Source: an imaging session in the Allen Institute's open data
# A motor cortex neuron that earned water without bursting more for it

For 38 minutes, the light from one neuron in a mouse's motor cortex pulled a water spout towards its mouth. The mouse succeeded on 90% of trials and improved quickly at the start, as mice do when they learn to control a single cell. Yet overall this neuron burst about as often between trials as during them, and no more often than before the task began. The spout ran mostly on the cell's resting glow and measurement noise, and runs of success and failure followed the slow rise and fall of that glow.

The mouse did have an effect on the spout, in the wrong direction. It licked too early, licking dimmed the neuron, and the spout slowed just short of the goal. This separated licking from drinking by about a second, and so exposed the clearest biology in the session. Some other neurons were active while the tongue chased the spout and fell quiet once it drank. Another stayed active for seconds after the chase, whether or not it had paid.

## The circuit and the task

The upper layers of motor cortex combine input from sensory cortex, frontal cortex and thalamus, and feed the deeper neurons that command movement. A brain–computer interface asks whether reward can single out one cell in this network. In published work on this task, the chosen or "conditioned" neuron raised its activity within tens of trials, more than its neighbours did, and moved the spout in brief bursts. Most of the travel came in the last second before reward (Daie and colleagues, 2026, bioRxiv preprint).

Here 41 hand-picked cells were imaged 58 times a second, 150 µm deep in primary motor cortex, which corresponds to upper layer 2/3. The mouse was a male, 89 days old. Water restriction had begun five days earlier, so he was probably new to the task. He carried the gene-editing enzyme Cas9, but the records name no edited gene, calcium indicator or cell type.

After 104 seconds of imaging at rest came 198 trials. Each began with a tone and the spout 7 mm from its goal. The spout advanced at a speed proportional to the conditioned neuron's brightness above a fixed threshold. If it arrived within 10 s, the next lick released water. A few seconds later it withdrew. The spout arrived on 179 trials, and the median trial lasted 6.5 s. The task was made harder four times, which cut the speed earned by a given brightness by 42% in all.

Brightness is given below as a percentage of a cell's baseline. It reflects calcium, and thus firing, but also includes light from surrounding fibres and the effects of tissue movement. All measurements come from this one session.

## Bursts supplied only a seventh of the spout's travel

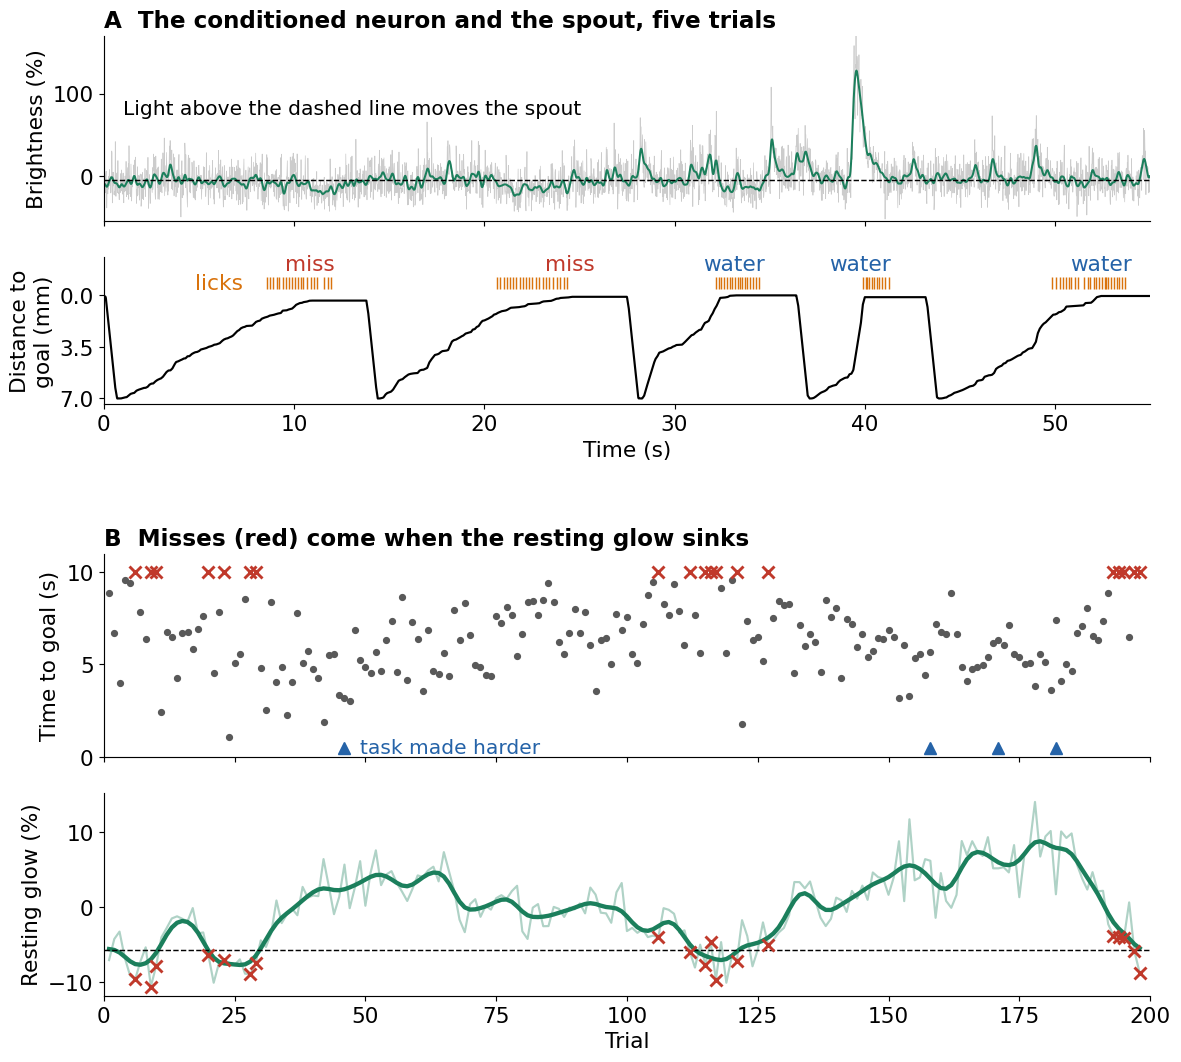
The conditioned neuron was plainly active. It produced 259 bursts, meaning calcium transients that stood clear of the noise. A typical one raised its brightness by 44% and had fallen by half about a tenth of a second after its peak. A large burst could throw the spout most of the way home, as in the fourth trial of panel A.

Such trials were rare. Bursts supplied about 14% of the spout's travel, and 73 of the 179 successes contained no detectable burst. In a typical success the last second covered only 0.9 mm of the 7 mm. The spout crept.

The cause was the threshold, which lay about 6% below the neuron's usual resting glow, its brightness between bursts. Noise also made the measured light flicker by 16% from frame to frame. Upward flickers advanced the spout, while downward ones could not pull it back. A simulated cell with the same glow and flicker, and no bursts at all, succeeded on 77% of trials. The real neuron's activity from the rest period would have succeeded on 99%.

Nor did the neuron clearly time its firing to the task. It burst 7.2 times a minute during trials and 6.2 times between them, a difference within chance, and 7.6 times a minute at rest. Had the trials started at random moments, the same activity would still have won 90% of them. A likely explanation is that reward came almost regardless of bursting, which left the circuit little reason to favour this cell.

One result does hint at control. From the first half of the session to the second, bursts during trials held at 6.9 and 7.5 a minute, while those between trials fell from about 7.4 to 5.1. The late preference for trials was borderline (p = 0.03 to 0.1, depending on what counts as a burst).

## A wandering glow drew the learning curve

Success rose from 77% in the first 30 trials to 100% in the next 30, and the median trial shortened from 6.8 to 4.9 s (panel B above). Over the same stretch the neuron's resting glow rose by 8%, equally during and between trials, which did little more than restore its level before the task. When the trials are replayed at a fixed difficulty with the glow held level, the improvement all but vanishes: 5.2 s against 4.9 s.

The gain did not last. The glow sank again in the middle of the session and at its end, and each time the misses returned, although the last five would have been successes at the starting difficulty. All 19 misses fell in the half of trials that followed the dimmest glow (p ≈ 0.04, allowing for slow drift in both).

Could the glow itself have been learned, as steady firing too fine to resolve? That cannot be excluded, but the conditioned neuron was not special. Its glow ranged over 16% during the session, while the median cell's ranged over 25%. It partly followed the field's average (correlation 0.6), but that average moved by only 4%, too little for simple bleaching or a change in laser power to be the cause. Measured drift of the tissue predicted only about an eighth of the conditioned neuron's slow variation. Changes in resting calcium, steady firing and local shadowing all remain possible.

## Licking braked the spout, partly by moving the brain

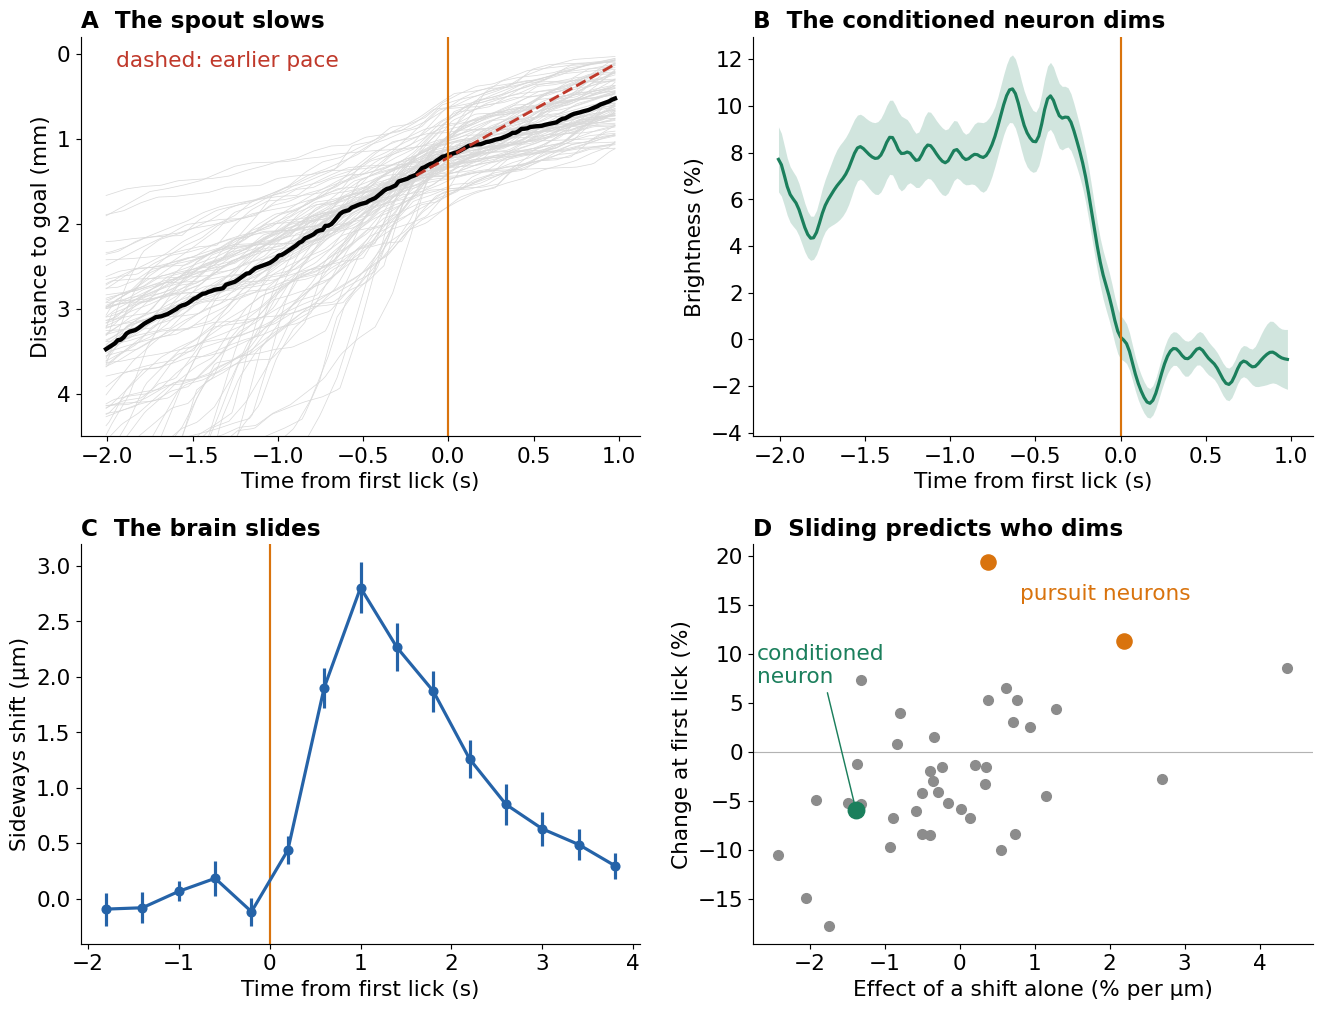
On 167 trials the mouse began licking before any water was available, at about seven licks a second. The tongue typically first touched the spout 1.0 mm short of the goal. As licking began, the conditioned neuron dimmed by 6% on average, enough to bring its glow down to about the threshold. Panels A and B show the 97 trials with more than a second of this dry licking, on which it dimmed by 9%.

Across all trials with licks, the drive to the spout fell from 1.11 to 0.79 mm per second after the first lick. At matching spout positions in randomly timed trials it barely changed, so the fall is not a by-product of the spout having just come close. Eleven of the 19 misses ran out of time after the mouse had started licking, with the spout a median of 0.27 mm from the goal. At their earlier pace, about five of them would have succeeded.

The whole field changed at the first lick: 25 cells dimmed and 12 brightened. This looks like a motor command with widespread inhibition around it, but much of it appears to be mechanical. Licking slid the brain sideways by about 2.4 µm (panel C), so that cells moved relative to the small windows through which their light was measured.

The microscope moved those windows to follow the tissue, but only once a second. Its nudges while the mouse was not licking revealed what a shift alone does to each cell. Cells that dimmed with a shift tended to dim with licking (correlation 0.52, panel D). Together with each cell's flicker in time with the tongue, this sensitivity predicted 43% of the differences between cells. The conditioned neuron lost 1.4% per micrometre, enough for about half of its dimming in the first second. Movement artefacts are a recognised weakness of experiments that feed imaging back to the animal (Mitani and Komiyama, 2018, Frontiers in Neuroinformatics). Here the artefact became part of the task.

Two observations point to real suppression too. The neuron's bursts were half as frequent during licking, 3.8 against 7.6 a minute. And two seconds after the first lick, when the windows had caught up and the slide no longer predicted which cells were dim, it was still about 10% down. The most plausible account is that the cell both slipped partly out of view and fired less.

## Two neurons followed the pursuit of water and fell quiet during drinking

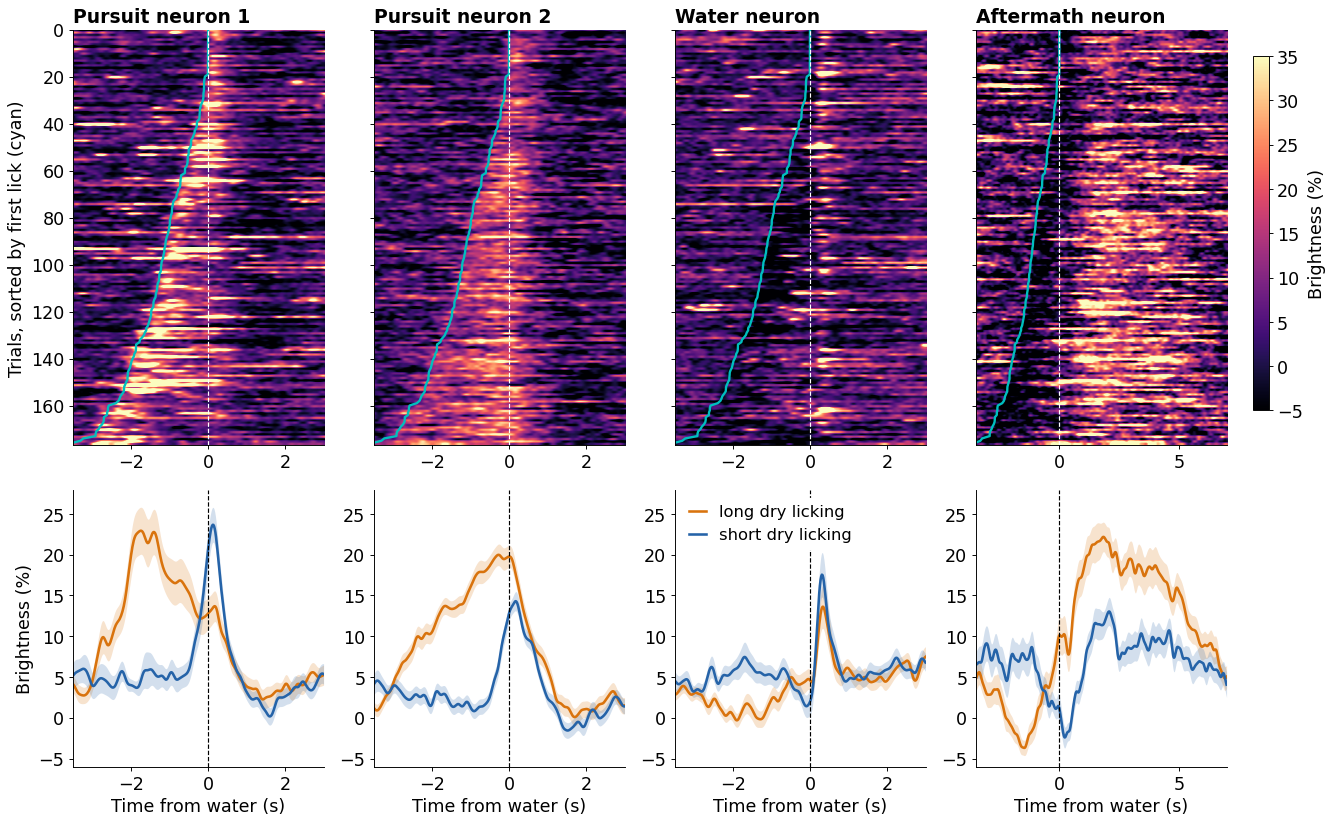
Because the delay from first lick to water varied, the same moment in a bout of licking could be either dry or wet. About a second and a half into a bout, the tongue was touching the spout equally often in both cases: 6.2 times a second on 49 trials that were still dry, and 6.0 on 39 trials in which water had come. Yet 18 of the 41 cells distinguished the two, and 12 of them were brighter during dry licking.

Two cells stood out. They were 20% and 18% above baseline during dry licking, but only 3% and 2% during drinking. Those wet bouts were about to end; with at least 0.7 s of drinking still to come, the cells stood at 5% and 9%. Both of these "pursuit neurons" leapt up around the first contact. The first then sagged, while the second climbed slowly as dry licking went on. Both had fallen halfway by 0.5 s after the water, although the tongue typically carried on for 1.2 s.

Sliding tissue does not explain this contrast. The first pursuit neuron was almost insensitive to sideways shifts. The second was sensitive, which may account for much of its initial rise, but the extra slide during dry licking would yield only about 3 points of its 16-point difference. Across the field, sensitivity to shifts only weakly predicted which cells told dry from wet (correlation 0.3).

Water was not needed to turn the pair down, however. On nine misses with sustained licking they also declined once the spout stopped, from 30% to 9% and from 23% to 12%, as the licking slackened. They seem to follow the attempt to reach the spout more than the absence of reward.

Tongue and jaw motor cortex is known to encode the direction of licks (Mayrhofer and colleagues, 2019, Neuron). A reasonable guess is that these two cells take part in long, aimed tongue movements, and drop out when brainstem rhythm circuits can handle the routine lapping. The climbing cell could instead reflect growing expectation. Tongue contacts alone cannot separate the two ideas.

## One neuron marked the water, and another outlasted the chase

A third cell in the figure above responded briefly when water arrived. It brightened by 10% on average, peaked 0.33 s after delivery, and was past half its height again by 0.5 s. It kept this timing whether the mouse had only just started licking or had been at it for seconds. Contact with the spout was therefore not its trigger. It could be responding to fluid on the tongue, the click of the valve or a change in mouth movement. Its response at the end of the nine misses averaged only 1%, but they were too few to make that difference secure.

A fourth cell behaved at first sight like a memory of reward. It peaked 1.9 s after the water and had declined only halfway by 5.3 s. The next tone typically came at 4.6 s, so this "aftermath neuron" carried its activity into the following trial.

Its activity did not require reward. It reached 20% after the nine misses with licking and 17% after rewards, and stayed at baseline after the eight trials with no licks. Its size depended on the preceding chase: 20% after more than 1.5 s of dry licking, and 10% after less than half a second. This relation was modest from trial to trial but survived allowance for time in the session (correlation 0.29). Two other cells showed it more strongly, at about 0.5, though they were also more sensitive to tissue movement.

The population as a whole showed no reliable difference in the first two seconds of a trial according to whether the last one had succeeded, although 19 misses make a weak test. The trace that one trial left on the next seems to concern what the mouse had done. Lingering mouth movements, arousal after exertion or a slow rebound from inhibition could each produce it.

## The conditioned neuron lost a response that earned nothing

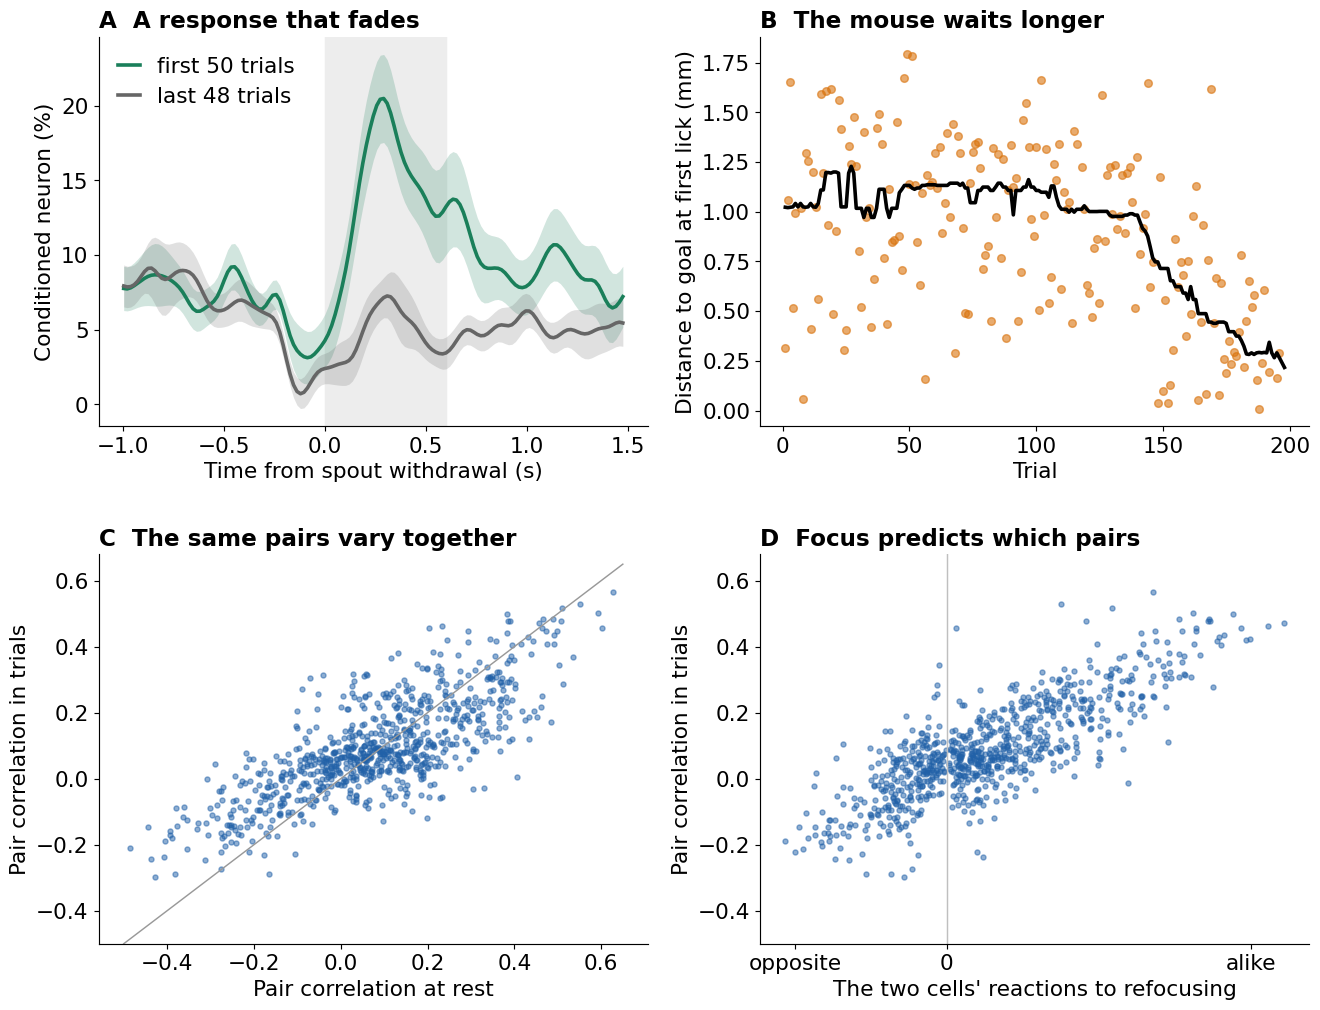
Early in the session, the conditioned neuron responded to the spout being pulled away, when its activity could earn nothing (panel A, where shading marks the withdrawal). Over the first 50 trials it brightened by 8.6%, more than any other cell. The response then shrank by quarters of the session to 6.3%, 4.1% and finally −2.3% (p = 0.0003 for the trend). This loss accounts for part of the fall in bursts between trials. The dip just before withdrawal arises because the apparatus waited for the neuron to be quiet.

The cell itself was not fading. Its bursts were as large in the last quarter as in the first, 49% against 45%, and the decline also held on withdrawals with no licking nearby. Of eight other cells excited by withdrawal, two clearly lost the response too, while four kept it at about 3%. Ten cells also kept a small response to the start of the trial, about 2%, throughout. The loss was thus confined to some cells. Habituation to the sound or touch of the retreating spout, or to a movement it provoked, is a plausible cause.

The mouse changed as well (panel B). For about 147 trials it began licking with the spout 1.05 mm from the goal. After that it waited progressively longer (median 0.42 mm), and dry licking shrank from 1.2 s to 0.3 s. Waiting avoided the brake and may have been learned. Fading thirst is the simpler explanation: licks after each reward fell from nine to seven by the end, and two late rewards went uncollected.

## Apparent partnerships between cells largely reflected the microscope's focus

Pairs of cells that fluctuated together before the task also did so while the mouse waited for the spout (panel C above). The average pair was only weakly correlated, about 0.09 in both states, but some pairs reached 0.6 at rest and others moved in opposition. Across 815 pairs, the pattern at rest matched the pattern in trials with a correlation of 0.77.

This looks like stable wiring, but much of it was optical. Once a second the microscope also checked its depth, and a tenth of a second later 30 of the 41 cells tended to step up or down in brightness in proportion to the error, as expected from automatic refocusing. Pairs that stepped the same way were correlated, and pairs that stepped opposite ways were opposed. This alone predicted two-thirds of the variation between pairs during trials (correlation 0.81, panel D).

With focus and sideways movement discounted, the number of pairs correlated above 0.4 at rest fell from 36 to 5. The weaker pattern that remained still carried over into trials, at 0.62. It could reflect shared inputs, light from shared surrounding fibres or leftover movement. The pursuit, aftermath and withdrawal responses survived the same allowance almost unchanged.

The conditioned neuron was barely sensitive to focus and belonged to no strong group. Its average correlation with the other cells during trials was 0.03, and when it burst the median cell brightened by less than 1%. The two pursuit neurons were also only weakly correlated at rest, at 0.1 to 0.2. Their joint activity in the task probably came from a common input engaged by reaching for the spout.

## What this session adds

This patch of cortex distinguished chasing water, receiving it and having just chased it, in different cells and over times from a third of a second to five seconds. The one cell on which reward depended kept its burst rate during trials, and lost its early response to the retreating spout. This does not contradict reports that single neurons can be conditioned, because the threshold here demanded little of the cell. It does show that a high success rate and a convincing learning curve can arise with no measurable increase in the bursting of the neuron being trained.

